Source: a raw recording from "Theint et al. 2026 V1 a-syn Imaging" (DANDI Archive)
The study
Lewy body dementias involve alpha-synuclein aggregates in cortical neurons and impaired visual perception. Thy1-jRGECO1a mice received alpha-synuclein pre-formed fibrils, which seed aggregates, or a control solution in primary visual cortex (V1), and were imaged awake through a cranial window over the following months.

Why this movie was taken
It is one of many recordings collected to compare spontaneous and visually evoked activity; nobody selected it for an event. Male mouse 122, awake and head-fixed, 7 months after injection, upper layers of V1, 72 µm deep; fibril or control injection is not stated. Left: jRGECO1a fluorescence, brighter when neurons and their processes fire; it does not report aggregates. Right: dF/F of the same field against each pixel's 30th percentile, black 0% to white +60%; faint flickering grain is photon noise. By protocol, gratings in one of 8 directions lasted 1 s with 3 s gray between; onsets and directions are not in the file. Clip 0 to 59.6 s, 150 frames, about 0.4 s each (4 raw frames averaged), an excerpt of 1500 raw frames; rigidly aligned and smoothed, motion in depth remains. Pixels 1.1 µm. Orientation may be rotated or mirrored.

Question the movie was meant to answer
What calcium activity, if any, occurs in this V1 field while gratings are shown, and where and when?

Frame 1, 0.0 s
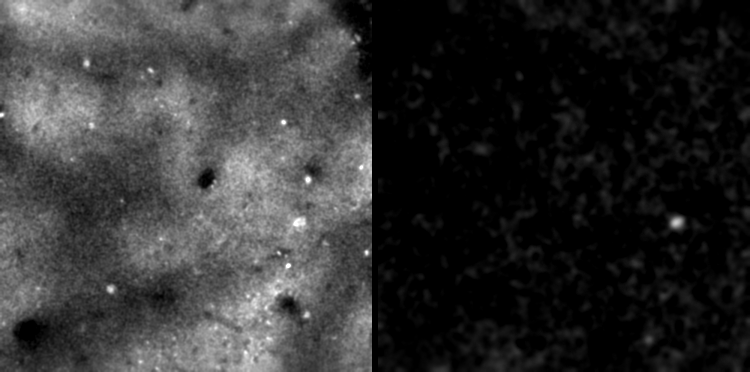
The field is superficial visual cortex, a mesh of fine processes fed by blood vessels. At 72 µm this is probably layer 1 or its border with layer 2, so most of the diffuse jRGECO1a signal should come from apical tuft dendrites and axons of Thy1-expressing pyramidal cells whose somata lie deeper. The unlabelled round holes and the dark corner are most likely vessels, which exclude the indicator. The scattered steady bright puncta may be dendrites in cross-section, swellings or indicator-filled lysosomes, which are known in Thy1-jRGECO1a mice [PMC6181368], so brightness alone does not show that they are firing.

When a neuron spikes, or its dendrite is strongly depolarised, calcium enters through voltage-gated channels and binds jRGECO1a, which brightens and then fades quickly: in V1 cells of Thy1-jRGECO1a mice the half-decay is only 0.11 to 0.18 s [PMC6181368], so a brief event can be over within one or two of these 0.4 s frames. Gratings should drive V1 cells tuned to their direction, while locomotion and arousal can activate them without a stimulus. The recording asks which of these elements respond, and when.

At the start the network is mostly quiet: the neuropil stays near baseline. One compact element, matching a bright structure in the raw image, is well above its own baseline. It is probably a small soma or dendrite in a calcium transient, though a shift in depth could mimic this, and one frame cannot show whether it is rising or decaying.

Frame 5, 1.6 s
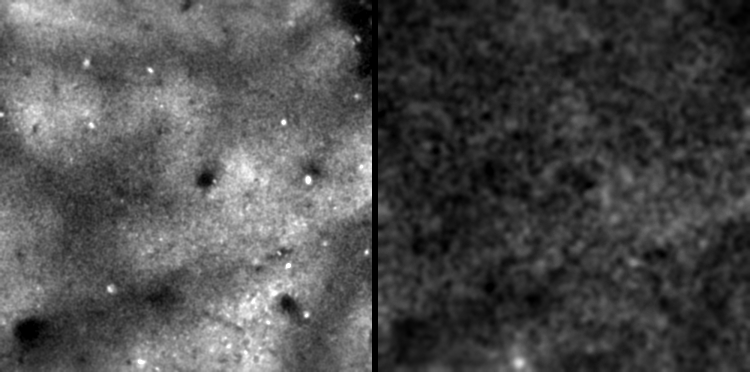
The neuropil has moved from quiet to modestly raised activity. Between 0.4 and 0.8 s dF/F lifts across nearly the whole field and stays up, strongest by 1.6 s in the bright neuropil between the vessels on the side where the first element lay. Vessel lumens stay dark, so the gain is centred on indicator-bearing tissue. Many dendrites and axons may be admitting calcium together, as during a grating or a rise in arousal, but no onset time is available to choose between them.

The compact element fades in steps. It is still well above its surroundings at 0.4 s, about 15% above them at 0.8 s and near their level by 1.2 s. That graded decline suits a calcium transient outlasting brief spiking. However, the field-wide step comes midway through it, a new punctum near the field's edge lasts to 1.6 s, and vessel outlines change slightly. A small shift in depth may therefore contribute.

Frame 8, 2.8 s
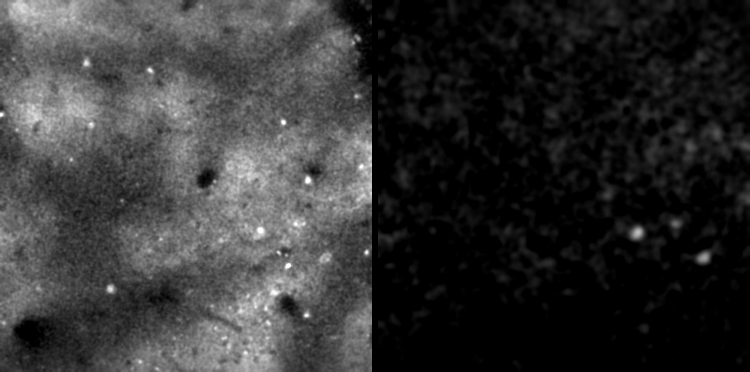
Activity has shifted from diffuse neuropil to a few compact elements. The neuropil eases after 1.6 s, partly recovers away from the bright puncta at 2.4 s, then drops sharply by 2.8 s, mostly near or below baseline on the side with the two large vessels. Falling dendritic and axonal calcium could contribute, but the abrupt, uneven loss also suggests the tissue moved in depth.

Against that fall, three neighbouring elements are raised. One is the compact element seen at the start: it comes back at 2.0 s and stays raised to 2.8 s, so it is repeatedly active or repeatedly in focus. Another, between the central round vessel and the puncta, appears at 2.4 s and strengthens. A third becomes prominent at 2.8 s and is ring-shaped in the raw signal, as expected for a small soma whose nucleus excludes indicator. Their staggered timing fits separate calcium transients, perhaps from spiking cells. However, the edge punctum disappears and a thin capillary sharpens meanwhile, so a drifting focal plane could also reveal cells one after another. Nothing here ties them to a grating.

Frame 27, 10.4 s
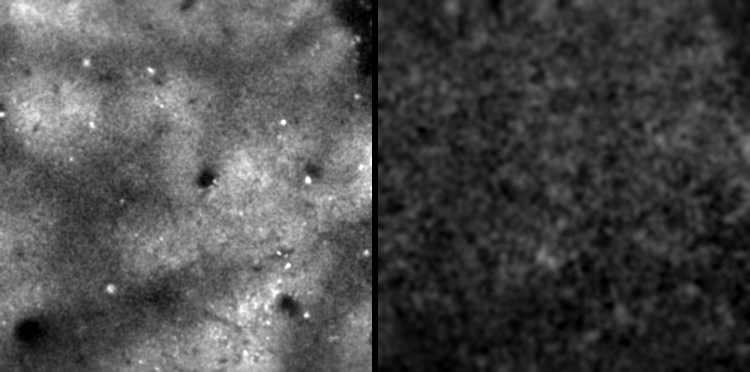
The tissue twice loses signal across the whole field, while individual small elements flicker on separately in between. Nearly everything is 10 to 15% lower at 3.2 to 3.6 s, and lower still at 7.6 to 8.4 s, deepest at 8.0 s. Such uniform loss and quick recovery point to brain movement or an optical change rather than silenced neurons. The two losses are roughly 4 s apart, about one grating cycle, so movement or responses tied to the stimulus are possible, but two events cannot establish a rhythm.

Of the earlier trio, the element from the start dominates at 4.0 s, and the ring-shaped one is bright again at 6.4 to 6.8 s. The element between the central round vessel and the puncta reappears at 6.8 s, again just before a loss, as at 2.8 s. The thin capillary stays visible throughout, so a one-way drift in focus does not explain these returns; repeated calcium transients or a repeating shift in depth could. Another element among the puncta is the strongest at 5.2 to 5.6 s, and one near the vessel beside the puncta stands out at 6.4 and 9.2 s.

By 10.4 s the neuropil is modestly raised and the compact elements are gone.

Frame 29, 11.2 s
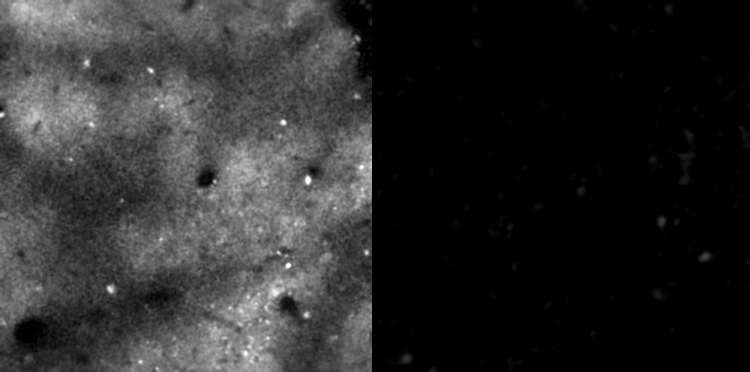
A few small elements brighten just before the whole field loses signal, and only the brightening is a candidate for neuronal activity. At 10.8 s, while the neuropil is still raised, compact elements rise on the side with the bright puncta. The strongest is the ring-shaped cell seen at 2.8 and 6.8 s, and it still stands about 30% above its surroundings at 11.2 s although everything around it has fallen. That fits a local calcium transient in a small soma. The element between the central round vessel and the puncta also returns at 10.8 s, as at 2.8 and 6.8 s.

By 11.2 s almost all the tissue is below baseline, as at 3.2 and 8.0 s. Neuropil spread over the whole field would not be expected to lose calcium this evenly within 0.4 s, and several vessel outlines change at once, so brain movement in depth or an optical change is more likely than inhibition. The same two elements preceding three losses about 4 s apart matches the grating cycle. It could mean cells driven by each grating, or tissue moving with each presentation and bringing the same cells into focus. The weak chain by a vessel beside a bright punctum could be displaced tissue.

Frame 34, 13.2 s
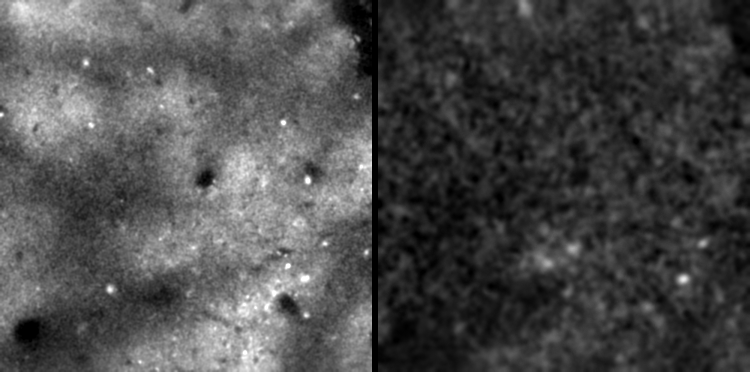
The tissue recovers from the field-wide loss, and several small elements become active as it does. The neuropil is still below baseline at 11.6 s, returns first on the side with the bright puncta, and is raised nearly everywhere by 13.2 s. This gradual, uneven ramp fits displaced brain settling back into focus better than a single synchronous response to a grating, although rising dendritic and axonal calcium could add to it.

The better candidates for activity are local. The clearest at 11.6 s is the compact element first seen at the start, about 40% above its dim surroundings and fading by 12.4 s, which fits another transient in that cell. An element near the central dark band is also above baseline by then, before the neuropil recovers; a neighbour joins it at 12.4 s, and both remain raised at 13.2 s. They may be neighbouring small somata, or dendrites of one cell, with sustained or repeated calcium entry. Beside the bright puncta, another element builds into a sharp new punctum by 13.2 s, probably a transient, but refocusing could also reveal it. The vessel-side chain vanished by 11.6 s, too briefly to establish activity.

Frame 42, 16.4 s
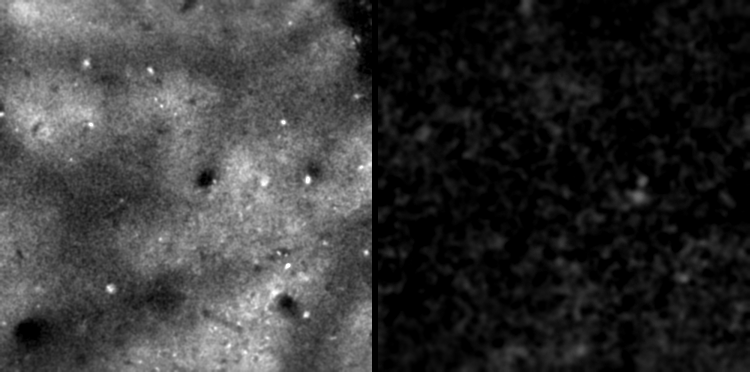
Several small elements become active in turn beyond the central dark band while the neuropil loses signal. The steadiest, a small cell just beside that band, is raised at 13.6 s, peaks at 15.2 s at about two-thirds above its surroundings and is largely gone by 16.0 s, when a close neighbour is faintly raised. A third, nearer the central round vessel, rises from 14.8 s and persists, joined by an adjoining element at 16.4 s, perhaps part of the same cell. These staggered courses fit separate calcium transients in small somata or dendrites.

The element between the round vessel and the puncta appears by 14.4 s, strengthens at 14.8 s and is nearly gone at 15.2 s. It was also raised at 2.8, 6.8 and 10.8 s, so it now recurs about every 4 s, the period of the grating cycle. Either it responds to most gratings whatever their direction, or the tissue shifts in step with the stimulus and brings it into focus.

Meanwhile, neuropil around the bright puncta falls below baseline by 14.4 s, and the rest sinks to about baseline by 16.4 s. A tilting shift in depth is likelier than inhibition. Two bright structures near the puncta vanish together by 14.4 s, so the sharp punctum I called a probable transient may instead have moved out of focus.

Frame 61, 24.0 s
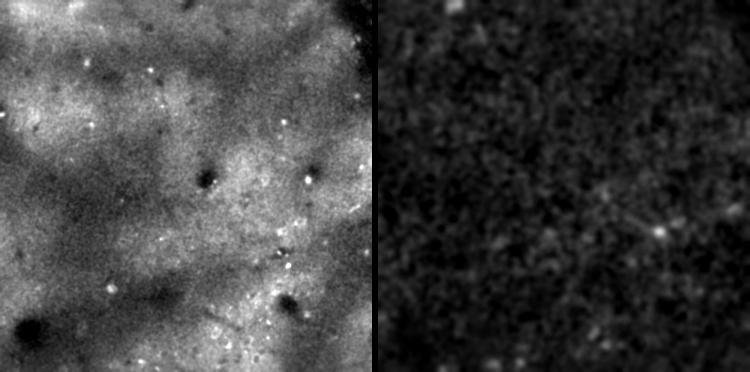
The strongest candidate yet for coordinated activity arises in the neuropil around the bright puncta. By 17.6 s this region brightens with many small elements in it, while most of the remaining field rises less, and by 18.8 s it has fallen slightly below baseline. The strongest element coincides with a ring-shaped structure, probably a small soma: it stands nearly 60% above its surroundings at 17.6 to 18.0 s, then falls smoothly to near them by 19.2 s, as a calcium transient would, and rises again at 19.6 s. The nearby capillary stays visible throughout, so shared calcium entry into local dendrites, axons and somata is plausible. Still, the opposite side is raised at 18.8 s, so tilting tissue could contribute.

At 21.2 s the whole field drops well below baseline and is mostly back by 22.0 s, again suiting movement or an optical change. The element between the central round vessel and the puncta is weakly raised at 18.8 s and clear at 22.8 s, keeping its spacing of about 4 s. Another among the puncta flashes strongly at 19.2 and again at 23.2 s, also 4 s apart. Of its neighbours, one is bright at 21.6 s despite the dimming and another at 24.0 s with a faint thin line meeting it, perhaps a soma or swelling with its dendrite. Separate transients are probable, although refocusing could reveal them.

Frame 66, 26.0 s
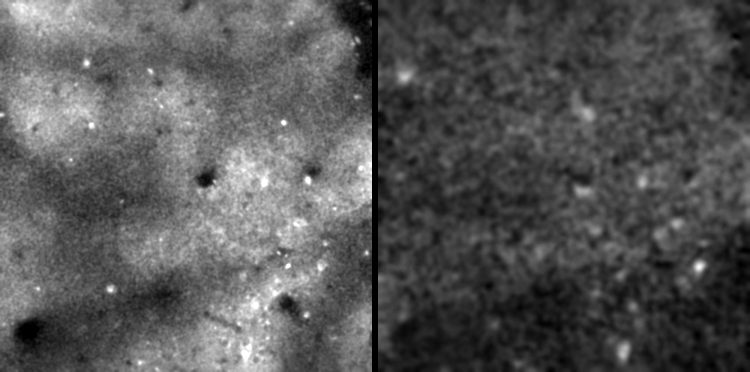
A few neighbouring small cells brighten repeatedly, then the neuropil rises over most of the field. The element I linked to a dendrite is about 40% above its surroundings at 24.0 s, drops to less than half of that at 24.4 s, returns at 24.8 s and fades again by 25.2 s without ever quite disappearing. In Thy1-jRGECO1a mice the indicator's half-decay is under 0.2 s [PMC6181368], so two brief bouts of spiking could do this; a bobbing focal plane could too. A second element nearer the round vessel is also raised from 24.4 s, more weakly at 24.8 s.

A well-timed candidate is the adjoining ring-shaped structure, probably a small soma and the cell seen active at the start, which rises at 25.2 s, peaks at 25.6 s and declines by 26.0 s. Two elements on the far side and one beyond the small vessel persist from 25.6 to 26.0 s, perhaps from calcium entry. The widespread neuropil rise at 26.0 s could reflect shared input or arousal, but paired dark and bright edges at a vessel show displacement too. No grating response can be assigned.

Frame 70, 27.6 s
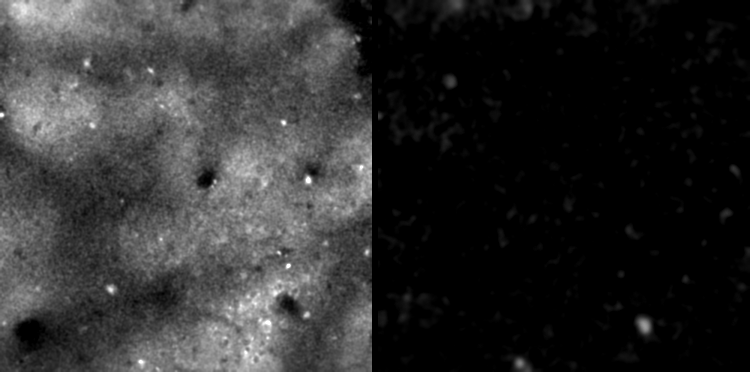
The neuropil reaches its highest level so far, then the field loses signal almost everywhere, while a small cell among the bright puncta stays active. The neuropil dips at 26.4 s, rises at 26.8 s to 15 to 20% above baseline over most of the field away from the puncta, weakens at 27.2 s and is below baseline nearly everywhere by 27.6 s, as at 8.0, 11.2 and 21.2 s. The thin capillary is less distinct and several bright structures vanish with that last drop, so brain movement in depth again explains it better than inhibition. Shared input or arousal may have contributed to the preceding rise.

The surviving element appears at 27.2 s and strengthens relative to its surroundings at 27.6 s, where the raw signal shows a ring, probably a small soma. Calcium entry is plausible, but the same shift could have brought that cell into focus. The element between the central round vessel and the puncta is faint at 26.4 s, strong at 26.8 and 27.2 s, and only a trace at 27.6 s. This course suits a jRGECO1a transient, yet it is the element that has recurred about every 4 s, again just before a loss, so a response to each grating and refocusing in step with the stimulus both remain possible.

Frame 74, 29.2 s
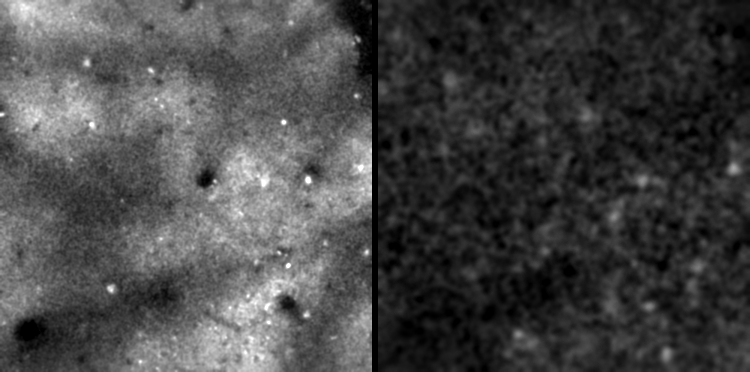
The tissue stays dim for nearly a second, then recovers almost everywhere at once, and a few small elements brighten as it does. The ring-shaped cell among the bright puncta loses its signal in steps: about 40% above its surroundings at 27.6 s, about 20% at 28.0 s and 10% at 28.4 s. Calcium leaving a small soma after spiking would fade like this. The thin capillary sharpens meanwhile, so some movement in depth is also under way and may exaggerate the fade.

Almost all tissue remains below baseline at 28.4 s, is slightly above it at 28.8 s, and rises modestly by 29.2 s. The capillary stays visible throughout, so a large shift is less evident here. Shared calcium entry into dendrites and axons could contribute, though so fast and uniform a step also suits movement or an optical change. Locally, one element beside the puncta strengthens from 28.8 s, while others near the central round vessel and at the field's edge appear at 29.2 s. These could be transients beginning in separate cells, but their decay is not yet seen. No grating response can be assigned.

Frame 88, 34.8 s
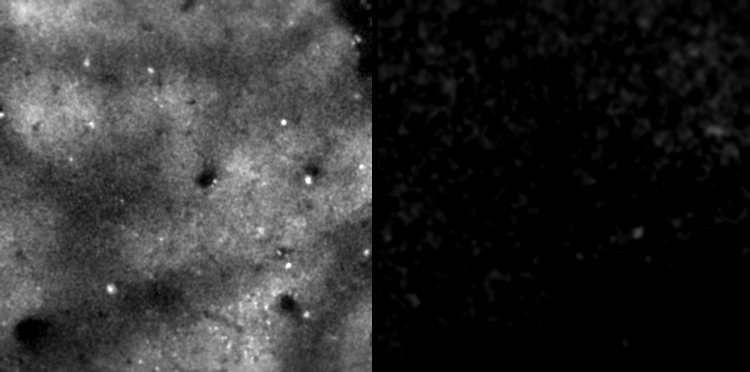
Small cells take turns brightening while the tissue keeps losing and regaining signal. Apart from one far-side element, the candidates at 29.2 s are essentially gone by 30.0 s, too brief to confirm as transients. The clearest activity comes at 32.0 s: two elements among the bright puncta stand well above baseline while most of the field is near or below it. One is the ring-shaped cell that led at 17.6 s. It jumps within a frame to about 50% above its surroundings and decays over 1.6 s, a transient-like course, and the other follows it. The neuropil around them is raised too and brighter by 32.8 s; a different element there dominates at 34.0 s. Local dendrites and axons may share calcium entry, but the capillary is less distinct by 32.8 s, so a tilting shift in depth could contribute.

The far-side element, a ring-shaped probable soma, is strong at 32.0 and 34.0 s but weaker between, from repeated spiking or bobbing in depth. The element between the central round vessel and the puncta is raised at 30.8 to 31.2 s and again at 34.4 to 34.8 s, still about every 4 s. At 34.8 s neuropil around the puncta falls below baseline while the far side stays near it, which suits tilt better than inhibition.

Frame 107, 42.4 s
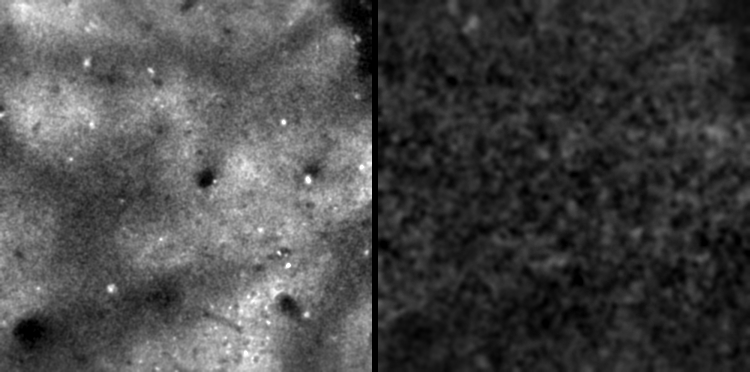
Small elements keep brightening in different places while the tissue rises and falls as a whole. The element noted at 34.8 s fades steadily and is nearly gone by 35.6 s. At that moment a separate neighbour beside it jumps to about 45% above its surroundings, then roughly halves with each frame to near their level by 36.8 s. So fast a rise and so smooth a decay suit a calcium transient in a second small soma. At 36.4 s one element near the puncta is briefly prominent, at 40.0 s a few among the puncta stand out in an otherwise dim field, and at 41.2 s the strongest is on the opposite side. Separate transients are plausible, since the thin capillary keeps much the same contrast throughout.

The first element returns weakly at 38.8 and 42.4 s, keeping its spacing of about 4 s. By 42.4 s neuropil is raised almost everywhere, with few compact elements. Arousal or shared input, including the visual stimulus, could drive widespread dendritic and axonal calcium, though so even a rise also suits refocusing or an optical change. The neuropil is less regular than that element: modest rises at 36.4 and 38.4 s come only 2 s apart, and no clear field-wide loss separates them.

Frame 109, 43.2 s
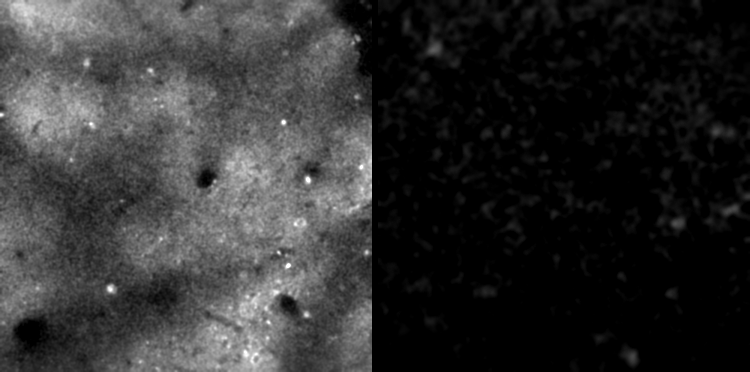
The tissue loses signal progressively from the bright-puncta side outward, while a few small ring-shaped cells come into view. Neuropil raised almost everywhere at 42.4 s has dropped around the puncta by 42.8 s, and most of the field follows to near or below baseline by 43.2 s. Calcium in dendrites and axons could decay this fast, but not obviously in such an order; a tilting movement in depth is likelier. The element between the central vessel and the puncta, which recurs about every 4 s, disappears as new rings become visible nearby.

Those rings, one between the vessels and another among the puncta, match local dF/F increases at 43.2 s and are probably small somata. An element at the nearby field edge also brightens. Spiking may have admitted calcium into these cells, but they are not distinct at 42.4 s, so refocusing could explain their appearance. No grating response can be assigned.

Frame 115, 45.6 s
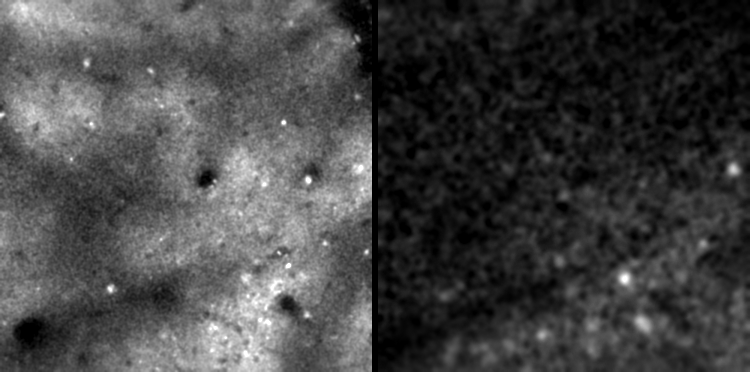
The neuropil regains signal from the bright-puncta side outward, and a few small elements become strongly active within it. That side reaches baseline or slightly above by 44.0 s and climbs further by 45.2 s, while most of the opposite side lags until the wider rise at 45.6 s. Shared calcium entry into local dendrites and axons could build this way, but the region that lost signal first also recovers first, which suits tissue tilting back.

The best local candidate lies among the puncta: an element faint at 44.4 and 44.8 s is clear at 45.2 s and still bright at 45.6 s. The capillary stays visible throughout, so calcium accumulating with repeated spiking is plausible. A neighbour appears at 45.2 s and becomes the strongest by 45.6 s, when another emerges at the field's edge. Refocusing may exaggerate these.

The ring between the vessels does not vanish at once. It stays 12 to 20% above its surroundings until 44.4 s and is lost by 44.8 s. A slow decline at one site while the neuropil around it changes is compatible with falling somatic calcium, though a gradual shift in depth could do the same. No grating response can be assigned.

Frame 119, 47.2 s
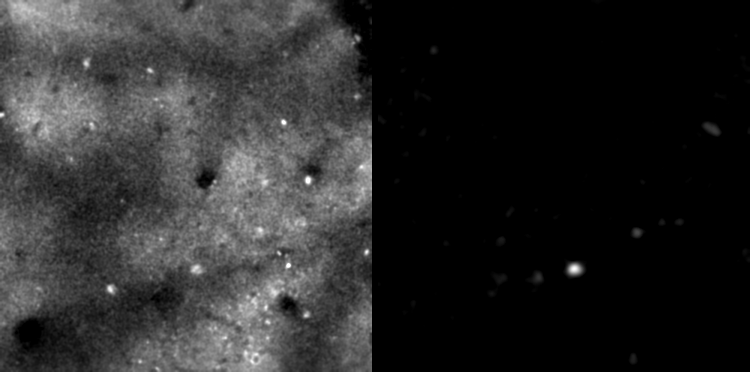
A small cell beside the dark band between the vessels becomes strongly active as the tissue around it loses signal. A faint ring with modest dF/F at 46.8 s, it is compact and bright by 47.2 s, about 80% above its surroundings while nearly everything else is below baseline. It is the cell that peaked at 15.2 s. This is probably calcium entering a small soma during spiking, since it brightens in the raw signal too, but two rising frames without a decay leave refocusing possible. The element between the central round vessel and the puncta, raised about every 4 s, is bright beside it at 46.8 s and fading by 47.2 s.

The neuropil, evenly raised at 46.0 s, falls first around the puncta and then almost everywhere by 47.2 s. That repeats the 42.4 to 43.2 s sequence about 4 s later, and a ring among the puncta again becomes distinct, so the tissue has probably tilted back to a similar depth.

The strongest element at 45.6 s is still bright at 46.0 s and much weaker at 46.4 s, as after a jRGECO1a transient. Of its two bright companions, one fades more gradually and the edge element drops within a frame, which the indicator's fast decay allows. No specific grating can be assigned to any of these.

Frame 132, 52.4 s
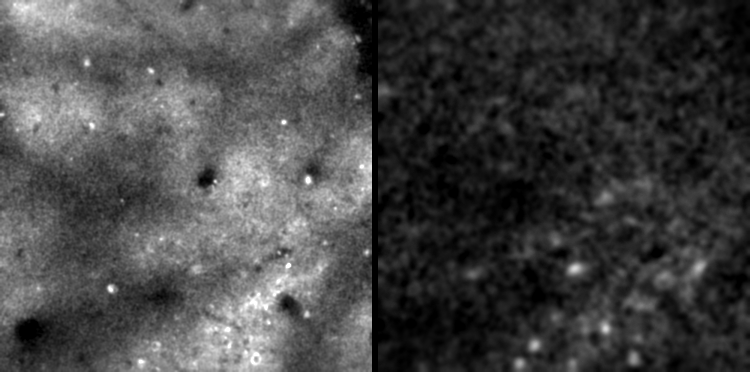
The small cell beside the dark band fires what looks like a complete transient, then returns, and by 52.4 s it is one of several small elements active together around the bright puncta. From about 80% above its surroundings at 47.2 s it falls to 37% at 47.6 s, 15% at 48.0 s and near their level at 48.4 s, halving or more with each frame. That smooth decay within a uniformly dim field supports spiking as the cause of its rise. It is raised again at 50.8 to 51.2 s, about 4 s later, falls to its surroundings at 51.6 s and is clear at 52.4 s. The element between the central round vessel and the puncta also returns at 50.8 s, so both may be driven in the stimulus cycle, or the tissue may revisit the same depth.

The neuropil is well below baseline everywhere at 47.6 s, rises modestly around the puncta from 48.8 s, falls far below baseline at 51.2 to 51.6 s, then is raised broadly by 52.4 s. These two losses are about 4 s apart. The thin capillary stays visible through both, favouring an optical change or slight movement over inhibition. Shared input to the puncta region could explain the later group, but a ring there sharpens too, so refocusing contributes.

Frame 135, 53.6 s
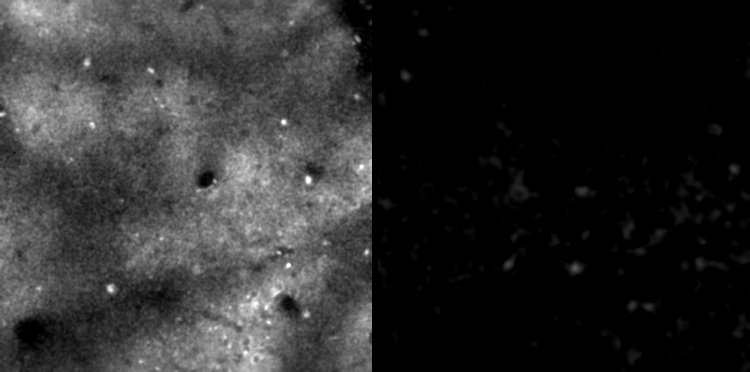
A small element beside the round vessel among the bright puncta gives one of this clip's more transient-like signals, just before the tissue loses signal again. Only a diffuse rise marks its location at 52.4 s. It is by far the strongest element at 52.8 s, with a weaker adjoining one, then fades at 53.2 s to a trace at 53.6 s. This fast rise and slower fall suits calcium entering and leaving a small soma or dendrite. The thin capillary stays visible throughout, though the field-wide loss probably exaggerates the fade.

The neuropil peaks around the puncta at 52.8 s, falls to a similar low level everywhere by 53.2 s and is below baseline nearly everywhere by 53.6 s. A ring among the puncta fades in the raw signal meanwhile, so movement in depth probably contributes. The small cell beside the dark band weakens, is nearly lost at 53.2 s and reappears at 53.6 s. Renewed spiking or bobbing could explain this, since the indicator can fade that fast. No grating response can be assigned.

